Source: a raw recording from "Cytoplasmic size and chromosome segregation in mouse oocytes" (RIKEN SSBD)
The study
Oocytes have an unusually large cytoplasm. The authors halve or double the cytoplasm of mouse oocytes, film controls alongside, and ask whether cytoplasmic size matters for the spindle, which has no centrosomes, and for how chromosomes are handled in meiosis I.

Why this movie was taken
It is one recording of many, collected to compare oocytes of different cytoplasmic size; the file name links it to Figure 1C. Whether this oocyte is halved, doubled or a control was not recorded. Left panel: confocal fluorescence, a maximum projection of 11 planes 4 µm apart, so depth is lost. Green (EGFP channel) is probably spindle microtubules and magenta (mCherry channel) probably chromosomes; both are inferred, as the archive names no markers. Right panel: transmitted light, middle plane only. The field is 53 µm (0.119 µm per pixel) and may not hold the whole cell. There are 200 frames about 5.04 min apart, from 0 to 1003 min; the stage at time 0 is not recorded. Twenty-six frames are missing and black. Jumps of the whole field are probably the microscope re-centring on the chromosomes. Contrast is fixed for this movie, images are smoothed, and bleaching is uncorrected.

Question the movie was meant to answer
How do the spindle and chromosomes behave over time in this oocyte, and how would that compare with oocytes of other cytoplasmic sizes?

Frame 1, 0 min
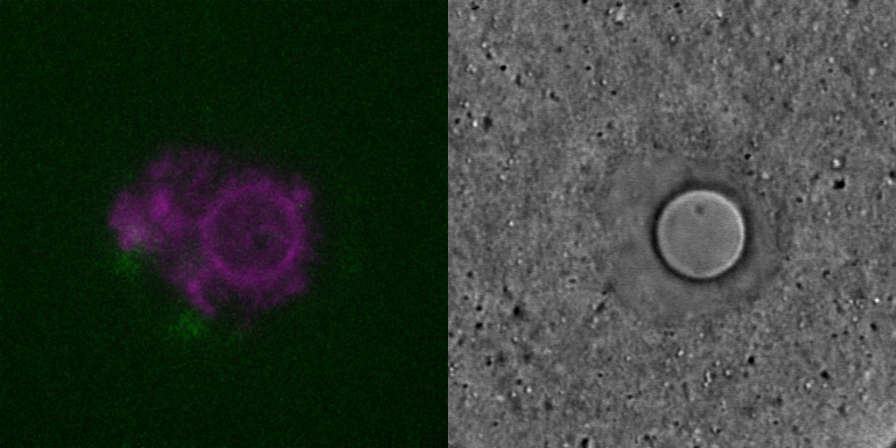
This is a mouse oocyte at the start of meiosis I, still holding its chromosomes in a large nucleus, the germinal vesicle. From other work, such an oocyte is released from prophase arrest when CDK1 activity rises. The nuclear envelope and nucleolus then disassemble, and acentriolar microtubule-organising centres (MTOCs), together with chromosome-driven nucleation, build a spindle without centrosomes. Homologous chromosomes must attach and align before anaphase, which normally sends one set into a small polar body. The experiment asks whether the volume of cytoplasm, by diluting or supplying shared factors, changes how well the spindle forms and how reliably chromosomes segregate.

Here the germinal vesicle is still recognisable as a granule-free zone roughly 20 µm across, containing a compact nucleolus about 10 µm wide. Chromatin rings the nucleolus, the "surrounded nucleolus" arrangement that other studies link to meiotic competence, with further clumps toward the nuclear edge. The diffuse chromosome-marker signal still confined to the nucleus suggests that the envelope is intact or only just failing; its faint outline cannot settle which. The probable microtubule marker gathers in two weak patches beside the nucleus, probably MTOCs with short microtubules, and no spindle exists yet. The oocyte's full outline is not in view, so its size class stays unknown.

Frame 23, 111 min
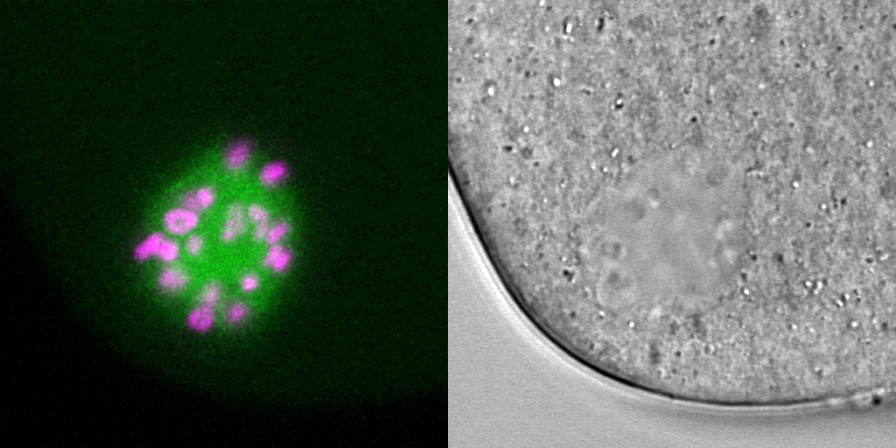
The oocyte has resumed meiosis and reached early prometaphase, with a spindle that is still an unpolarised ball of microtubules. The germinal vesicle stays clearly outlined until about 45 min, so the envelope was probably intact at time 0. At 50 min the nuclear outline is blurring and the nucleolus has shrunk from about 11 to 8.5 µm, and by 55 min both are gone. The chromatin has then compacted into bright threads, densest where the nucleolus was, so the perinucleolar chromatin probably condensed in place.

Microtubule signal stays weak at 55 min, appears around the chromosomes by 76 min, then rises steeply. Rising CDK1 activity, chromosomal Ran-GTP and MTOCs probably drive this local nucleation. By 111 min the chromatin has resolved into separate bodies, one ring-shaped as expected of a bivalent joined by two chiasmata. Most lie around the ball's margin, probably pushed outward along microtubules, as other mouse oocyte studies report.

The ball's centre also comes to lie about 17 µm from the projected cortex at 111 min, against about 23 µm at 76 min, through drift, rotation or early movement.

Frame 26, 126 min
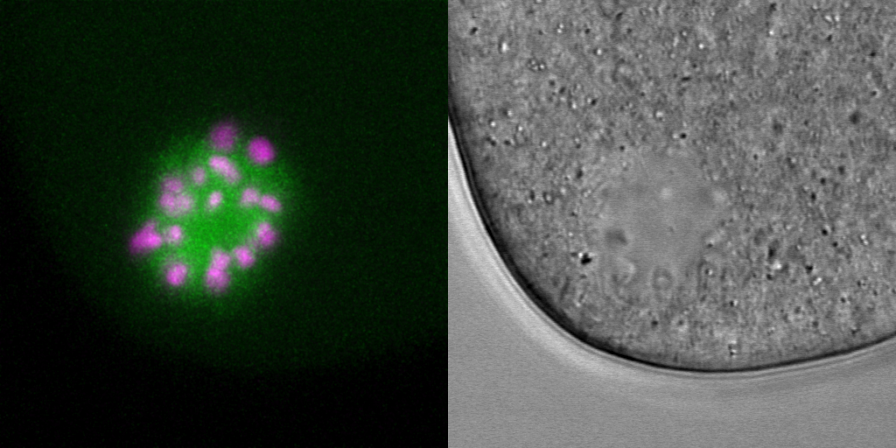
The oocyte stays in early prometaphase. Its spindle is still a microtubule ball with no poles or long axis, and the bivalents have not formed a plate. Most still lie around the ball's margin, as they appear in projection. The two outlying bivalents on the side away from the nearest cortex and the cluster on the cortical side keep their places, while others shift by a micron or more and turn between frames, so the ring shape seen at 111 min is no longer recognisable. This suggests loose, changeable microtubule contacts; in other mouse oocyte work, stable end-on attachments come later, during and after bipolarisation.

The chromosome array narrows gradually along its longest dimension, from about 23 to 20 µm, and the granule-free zone also looks smaller. Motors may be gathering microtubules inward, but rotation or a focus change could contribute. Microtubule signal no longer rises clearly, so the spindle may now be reorganising more than growing. The array stays at a similar distance from the cortex, so there is no sign of migration yet.

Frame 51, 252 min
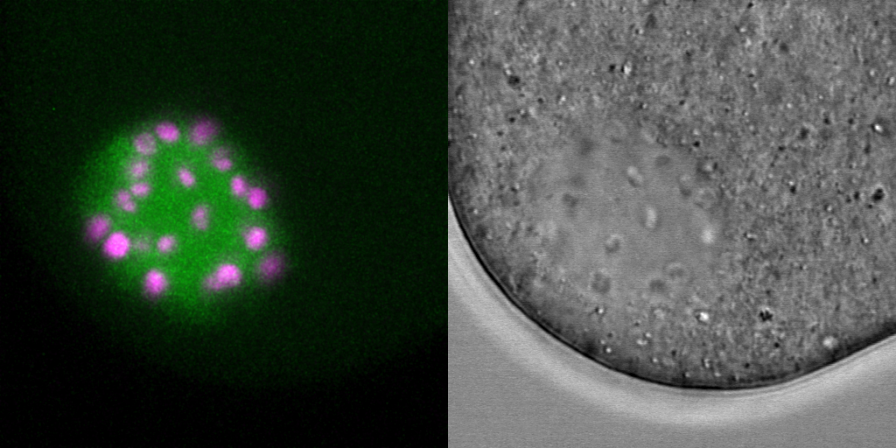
The oocyte's spindle gains a long axis, but its bivalents have not settled at an equator in any side-on view. The microtubule ball, about 20 µm across at 126 min, begins to stretch at about 146–156 min, becomes a broad ellipsoid roughly 32 µm long by 166 min and reaches about 35 µm by 181–192 min, with blunt ends instead of focused poles. Outward sliding of antiparallel microtubules by kinesin-5 (KIF11), which elongates spherical spindles in other mouse oocyte work [PMC12457643], together with MTOC sorting, probably drives this, so the narrowing noted at 126 min was temporary.

Bivalents spread along the whole ellipsoid until about 212 min, a few at or beyond its ends, and keep changing position, which suggests that balanced attachments are not yet established.

After 212 min the spindle looks shorter, and by 252 min it is nearly round, about 25 µm across, with most bivalents in a rough ring near its edge. Its projected area falls by about a quarter with little brightening, which fits a spindle tilted toward the viewing axis better than one whose microtubules have compacted. Seen that way, the ring could be a prometaphase belt, in which bivalents gather around the spindle surface near the future equator [PMC12457643]. Partial loss of bipolarity remains possible. No anaphase or clear migration to the cortex is visible.

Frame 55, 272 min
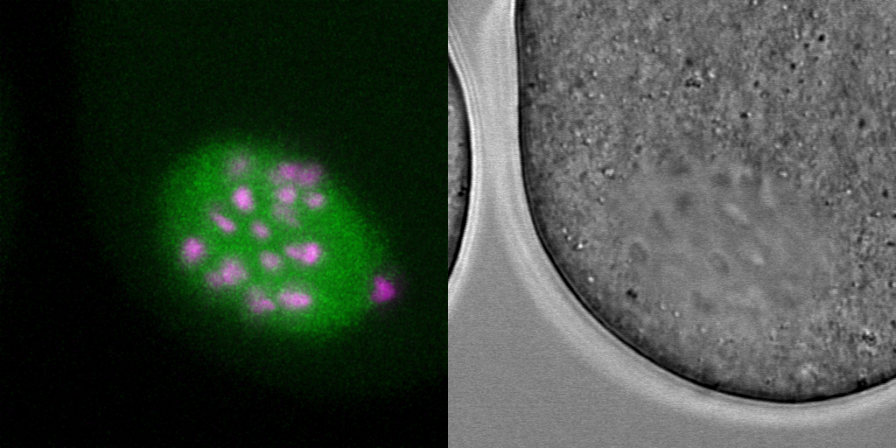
The oocyte's spindle is again clearly elongated, and most bivalents now occupy its middle, which suggests that congression is under way. The nearly round spindle of 252 min becomes an ellipsoid roughly 29 by 20 µm, with most of the change by 262 min. Such a rapid return fits a tilted spindle swinging back into the viewing plane better than collapse and regrowth, though sliding by kinesin-5 could contribute. If so, the ring of bivalents seen at 252 min was probably the same array viewed nearer end-on.

All but one bivalent lie in a loose band about 14 µm deep along the spindle axis, leaving both blunt ends largely clear, whereas at 166–192 min they spread along the whole spindle. This resembles the prometaphase belt of other mouse oocytes, an equatorial gathering that precedes a true plate [PMC12457643]. Several bivalents in the spindle interior look drawn out roughly parallel to the axis, perhaps because sister kinetochore pairs are coming under opposing pull. The exception sits at one spindle tip, increasingly separated from the rest, and is probably attached to one pole only or not properly captured.

The bivalents still form no tight plate, and the spindle shows no clear migration to the cortex.

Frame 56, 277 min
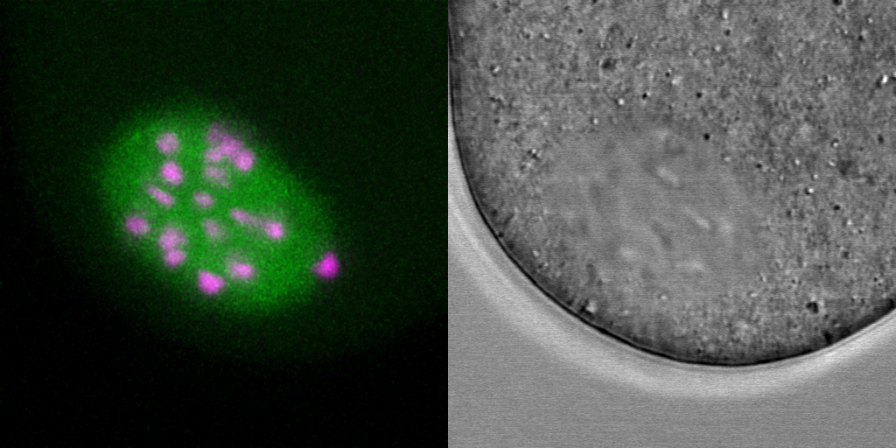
The oocyte remains in prometaphase, and congression makes no net progress. The spindle keeps its length of roughly 31 µm and its blunt ends. The bivalent band is slightly deeper along the axis, about 16 µm against 14 µm, and a few bivalents on one flank have shifted up to about 2 µm toward the pole opposite the outlier.

The clearest change is mid-spindle: a body that was bright at one end with a short tail has drawn out into two parts about 4.5 µm apart, joined by faint signal along the axis. This may be one bivalent stretched by opposing kinetochore pull, its homologues still held by chiasmata, or two overlapping bivalents moving apart; the projection cannot decide. It is not evidence of anaphase, since the others stay together.

The outlier remains at its spindle tip, so its attachment has probably not been corrected. The spindle lies perhaps 1–2 µm nearer the cortex beyond that tip, too little to call migration.

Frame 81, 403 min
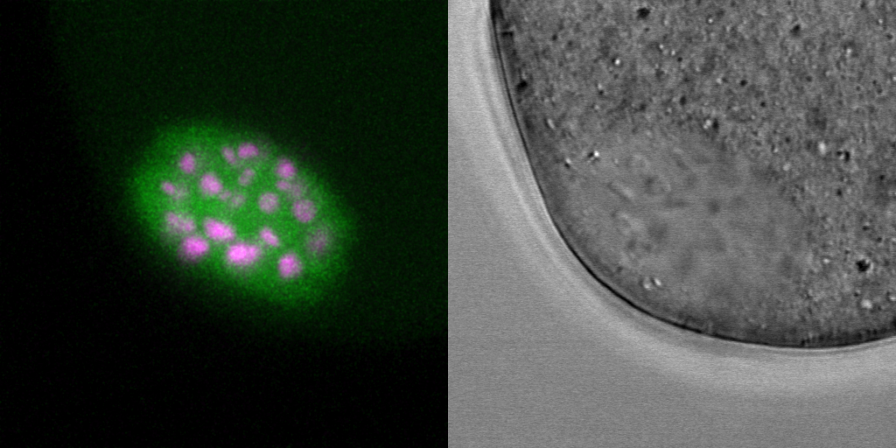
The oocyte has brought its bivalents to the spindle equator, reaching an approximate metaphase I. The outlier is still at its tip at 282 min, has moved inward by 287 min and has joined the rest by 297 min; it is absent from both ends when the spindle lies side-on at 318 and 343 min, so its attachment was probably corrected. From 318 to 343 min the array's depth along the spindle falls from about 19 to 9–11 µm, giving a single plate across a spindle about 32 µm long. Balanced kinetochore pull and plus-end-directed motors on chromosome arms probably hold the bivalents there.

The plate bends by 363 min, and by 403 min separate bivalents cover most of a shorter spindle outline, about 28 by 17 µm. Spindle tilt, turning the plate toward face-on, probably explains most of this; their spread of nearly 19 µm along the axis leaves room for some real loosening.

The spindle's centre comes gradually nearer the projected cortex, from about 15 µm at 277 min to 13 µm at 403 min, with the spindle's flank facing it. This steady approach fits slow migration, though drift or rotation could add to it. No anaphase or polar body is visible.

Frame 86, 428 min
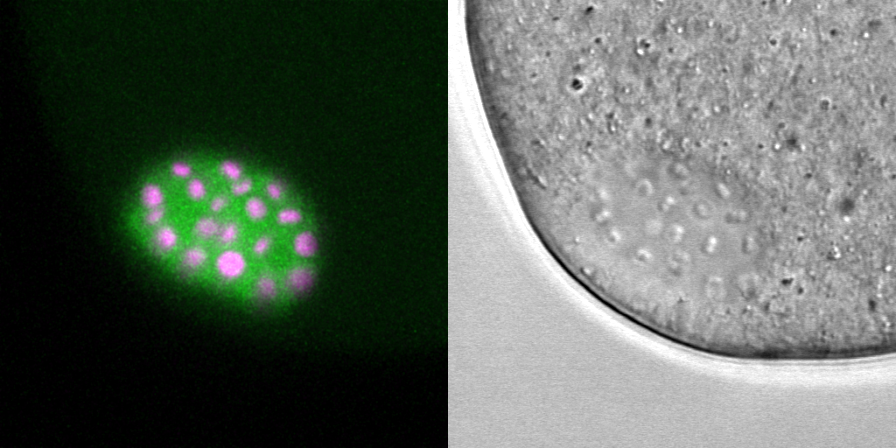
The oocyte probably still holds its bivalents in a metaphase I plate, now turned toward face-on, inside a spindle that also appears to be compacting. Spindle ends that projected well beyond the bivalents until 408 min are much shorter by 413 min, and the outline falls from about 28 by 17 to 24 by 16 µm. Nearly 20 rounded bodies fill it to its edge, close to the 20 bivalents a mouse oocyte should have. Many are sharp together in the single transmitted-light plane, as expected for a plate lying flat in focus.

Tilt is therefore likely, but it is probably not the whole story. The microtubule signal brightens by about a quarter as the outline shrinks, whereas the nearly round view at 252 min came with little brightening, so microtubules are probably packing into a smaller spindle as well. A position nearer the focus could contribute.

From 413 min most bivalents keep recognisable neighbours while the array shifts and turns as a unit, unlike the earlier shuffling, which suggests stable attachments to both poles. Separation along the spindle axis would be hidden in this view, but nothing indicates anaphase. The spindle's nearer edge stays only 3–4 µm inside the projected cortex.

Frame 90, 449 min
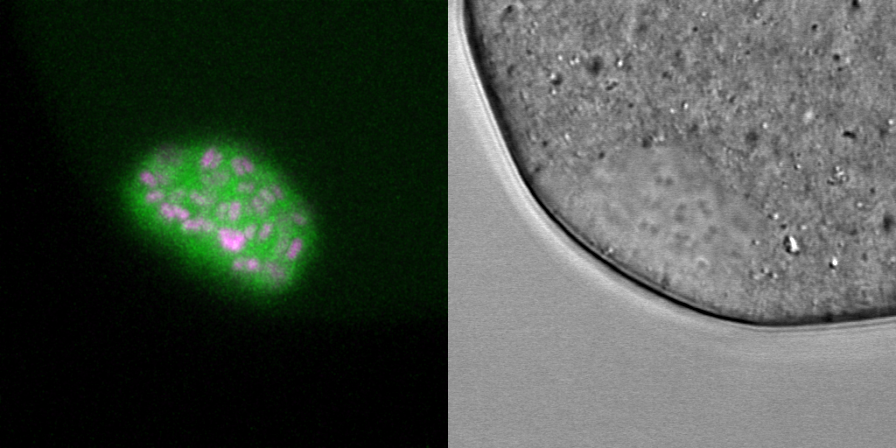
The oocyte probably enters anaphase I at the end of this interval, with the homologues of its bivalents coming apart. Until 444 min about 18–19 compact bivalents keep a recognisable arrangement, supporting a stable, near face-on metaphase plate. Five minutes later, smaller and mostly fainter bodies, many in close pairs, replace them across the same area.

So abrupt and widespread a change fits separase cutting cohesin along the chromosome arms after the anaphase-promoting complex is activated. The homologues, probably moving mainly along the viewing axis, would project as slightly offset, overlapping pairs, each with half the DNA. Some pairs could instead be sister chromatids splaying within one homologue, and a tilt or focus change could contribute; two separated sets are not yet resolved.

One body stays much brighter, through overlap or perhaps delayed separation. The spindle outline hardly changes, and no polar body is visible, though a bulge above or below the plane would be missed.

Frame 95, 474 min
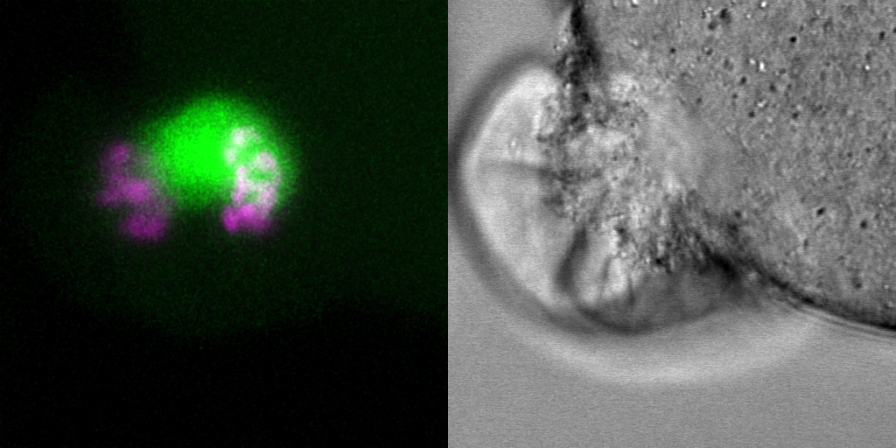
The oocyte is in anaphase I and has begun extruding its first polar body, confirming the homologue separation inferred at 449 min. By 454 min the smooth cortex beside the spindle has pushed out a folded, granule-poor bulge, which keeps enlarging to roughly 35 µm across its base. In other mouse oocyte work, chromosomal Ran-GTP polarises cortical actin and myosin, and falling CDK1 activity permits this protrusion.

Two chromosome sets begin to resolve at 459 min and lie about 14 µm apart at 474 min, one in the bulge and the other on the oocyte side. The spindle axis has probably swung into the viewing plane, so part of this apparent separation is rotation. A bright, elongated body remains between the sets through 464 min, perhaps a lagging chromosome; by 474 min no chromatin is evident in the gap.

Microtubule signal brightens and concentrates between the sets, probably as antiparallel bundles form the central spindle, though overlap in projection may contribute. Cytokinesis is not complete.

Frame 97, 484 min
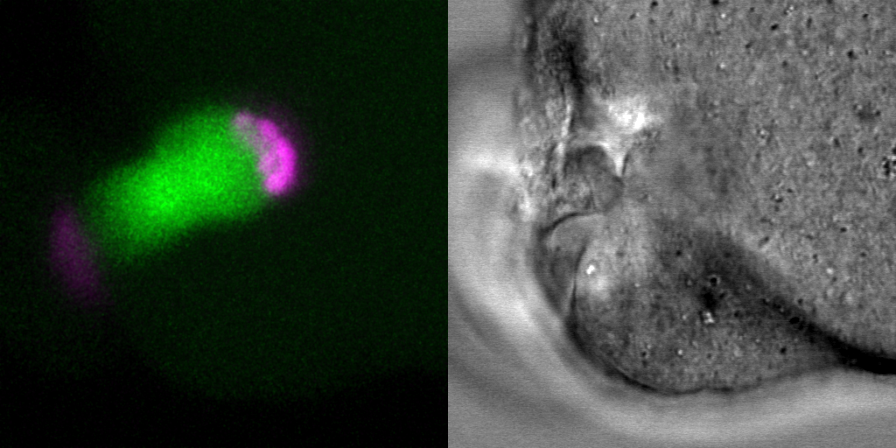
The oocyte is in late anaphase I, pushing its homologue sets far apart before cytokinesis. The projected gap between sets almost doubles in 10 min, from about 14 to 26 µm, probably through anaphase B: antiparallel microtubules slide apart and the central spindle elongates. Further rotation into the viewing plane may add to this. Microtubules now span most of the gap as a broad bundle about 11 µm wide, with no clear constriction and no chromatin visible between the sets, so there is no sign of a persistent lagging chromosome.

The oocyte-side set has packed from separate bodies into a curved plate. The outer set is also band-like but dim and blurred, probably lying deeper.

The formerly granule-poor bulge now holds granular cytoplasm, which has probably flowed in, though focus may contribute. A dark cleft partly divides it from the oocyte, perhaps an ingressing furrow. This large lobe lies beside the spindle axis rather than around the outer set, so the polar body's final boundary and size remain unsettled.

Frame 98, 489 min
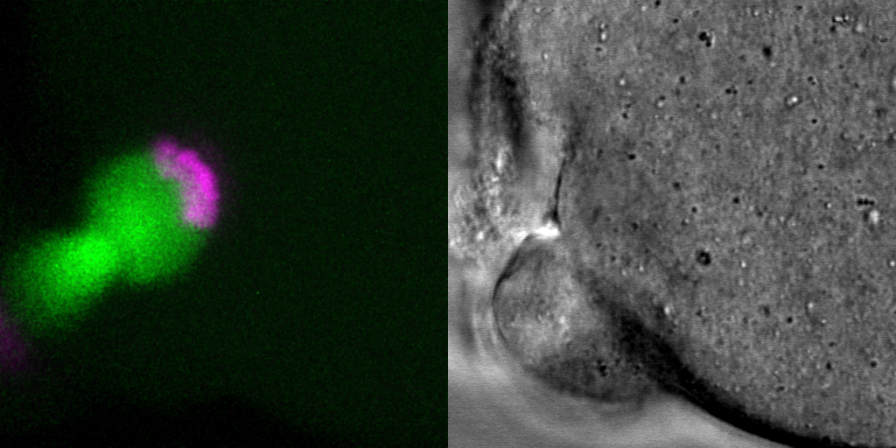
The oocyte now appears to be starting cytokinesis across the middle of its anaphase I spindle. The even microtubule bundle of 484 min has gained a waist, narrowing from about 11 to 7 µm, with a brighter outer half and a broader, dimmer oocyte-side half. The waist lies close to the tip of the cleft between oocyte and lobe, so an actomyosin furrow is probably pinching the bundle, guided by central spindle signals to RhoA. Compaction of midzone bundles or a change of tilt could contribute.

The homologue sets are at least 29 µm apart, against about 26 µm, so anaphase B probably continues; the dim outer set is partly beyond the field. No chromatin lags in the visible gap.

The lobe has shrunk in this plane from about 30 to 20 µm across, perhaps because cytoplasm returned to the oocyte as the furrow tightened, or because focus changed. The outer set still projects beyond its edge, so polar-body size remains unsettled.

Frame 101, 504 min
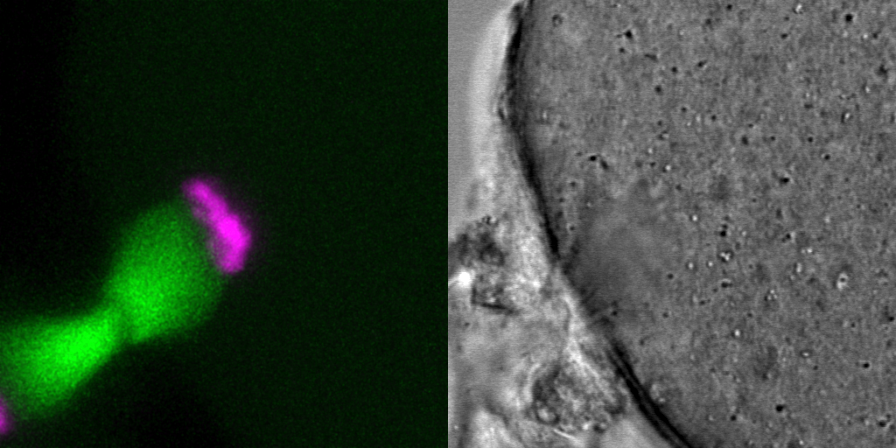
The oocyte is advancing cytokinesis while still pushing its homologue sets apart. The spindle's waist tightens from about 7 to 5 µm, and microtubules flare from it into an hourglass, as expected when an actomyosin furrow squeezes the central spindle. The waist projects close to the oocyte's cortical edge, now smooth and continuous beside it, which supports a furrow pinching off a polar body. Microtubules still cross it, so the final cut has not been made.

The sets are now at least 34 µm apart, with the outer one partly outside the field. Much of the visible gain is between waist and oocyte-side set, so anaphase B probably continues, though tilt may add to it. That set has straightened into a compact plate about 12 by 3 µm, with no chromatin lagging behind it.

Granules are excluded around the oocyte-side half-spindle. The rounded lobe has become irregular material outside the cortex, through collapse or a changed focal plane, so polar-body size remains unsettled.

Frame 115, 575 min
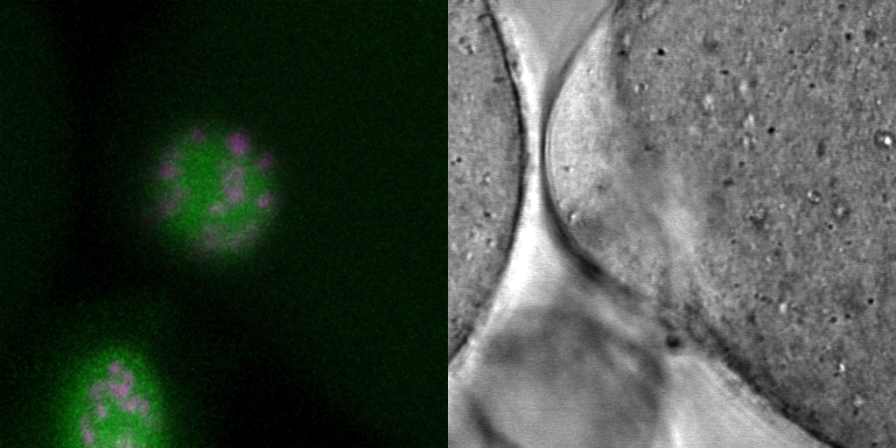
The oocyte has largely completed division into oocyte and first polar body, and is moving directly toward meiosis II. The furrow continues to squeeze the central spindle, whose waist narrows from about 5 to 2 µm by 539 min; by 549 min a gap separates the two microtubule halves. A thin midbody bridge could remain unseen, so abscission is unproven.

The oocyte's compact chromosome plate loosens at 539 min and resolves into separate chromosomes by 549 min, with no nucleus visible. By 575 min they surround a microtubule ball about 15 µm wide, probably as renewed CDK1 activity and chromosomal nucleation rebuild a spindle. Spreading of the plate and loss of midzone bundles probably explain much of the dimming.

The polar body probably forms the blurred rounded cell outside the oocyte, where the other chromosome set also separates within microtubules. The oocyte cortex bulges into a granule-free cap beside its new spindle, probably through Ran-driven actin assembly.

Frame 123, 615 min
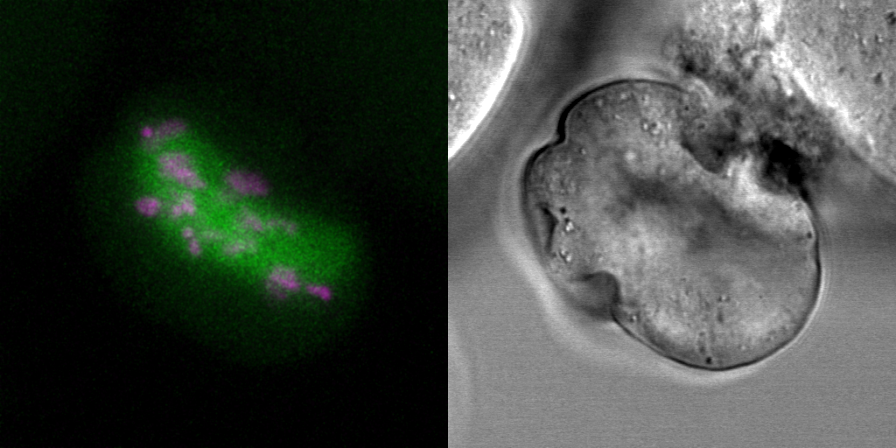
The first polar body now comes into view, probably because the microscope's automated centring switched chromosome sets. The oocyte's own microtubule ball, still ringed by chromosomes at 580 min, leaves past the oocyte-facing end of the polar body between 585 and 600 min, so progress to meiosis II can no longer be judged here.

The polar body, now in focus, is a large intact cell, roughly 36 by 27 µm, which largely settles the size left open earlier and weakens the idea that it collapsed. It has probably inherited enough cytoplasm to stay in an M-phase-like state: its chromosomes remain condensed, with no nucleus, and microtubules form a blunt spindle-like mass.

That mass stretches to about 37 µm at 585 min, with a small row of chromosomes near one end and most of the others toward the opposite end, and the cell is hourglass-shaped at 590 min. This could look like a division, but by 595–600 min the cell rounds, the mass shortens to about 24 µm and the chromosomes mix again, so neither anaphase nor cytokinesis was completed. The cortex folds within minutes, probably through actomyosin contraction. By 615 min the mass has turned and again spans about 31 µm; deformation and tilt could explain this without real growth. Chromosomes form no plate, suggesting poorly balanced attachments.

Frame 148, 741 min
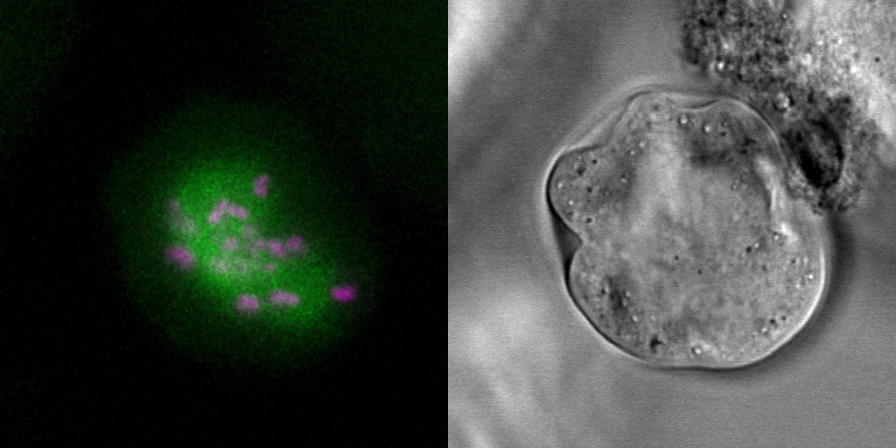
The first polar body is still M-phase-like but fails to organise a stable, aligned spindle. Its chromosomes stay condensed, with no nucleus, and many resolve into short, sometimes two-lobed bodies, perhaps sister chromatids still joined at their centromeres. They never form a plate. Their spread repeatedly lengthens and shortens with the microtubule mass: about 28 µm at 630 min, under 20 µm at 635–640 min, about 28 µm again along a long mass by 701 min, and shorter at 741 min. Groups separated by gaps at 701–721 min do not persist, so this is not anaphase. Weak poles and unbalanced attachments are probable causes, but tilt and deformation also alter the projected shape.

Deep cortical folds appear on different sides, facing the debris-covered side at 675 min and opposite it at 721 min, then relax without dividing the cell. Actomyosin probably drives this unstable contraction.

A separate microtubule-rich cell lies at the field's edge, away from this oocyte, and comes and goes until about 675 min. The same kind of neighbour, containing chromosomes, was already there at 590 min while the oocyte's own microtubule ball still lay on the opposite side. It is therefore probably a neighbouring oocyte's polar body, not this oocyte's second spindle.

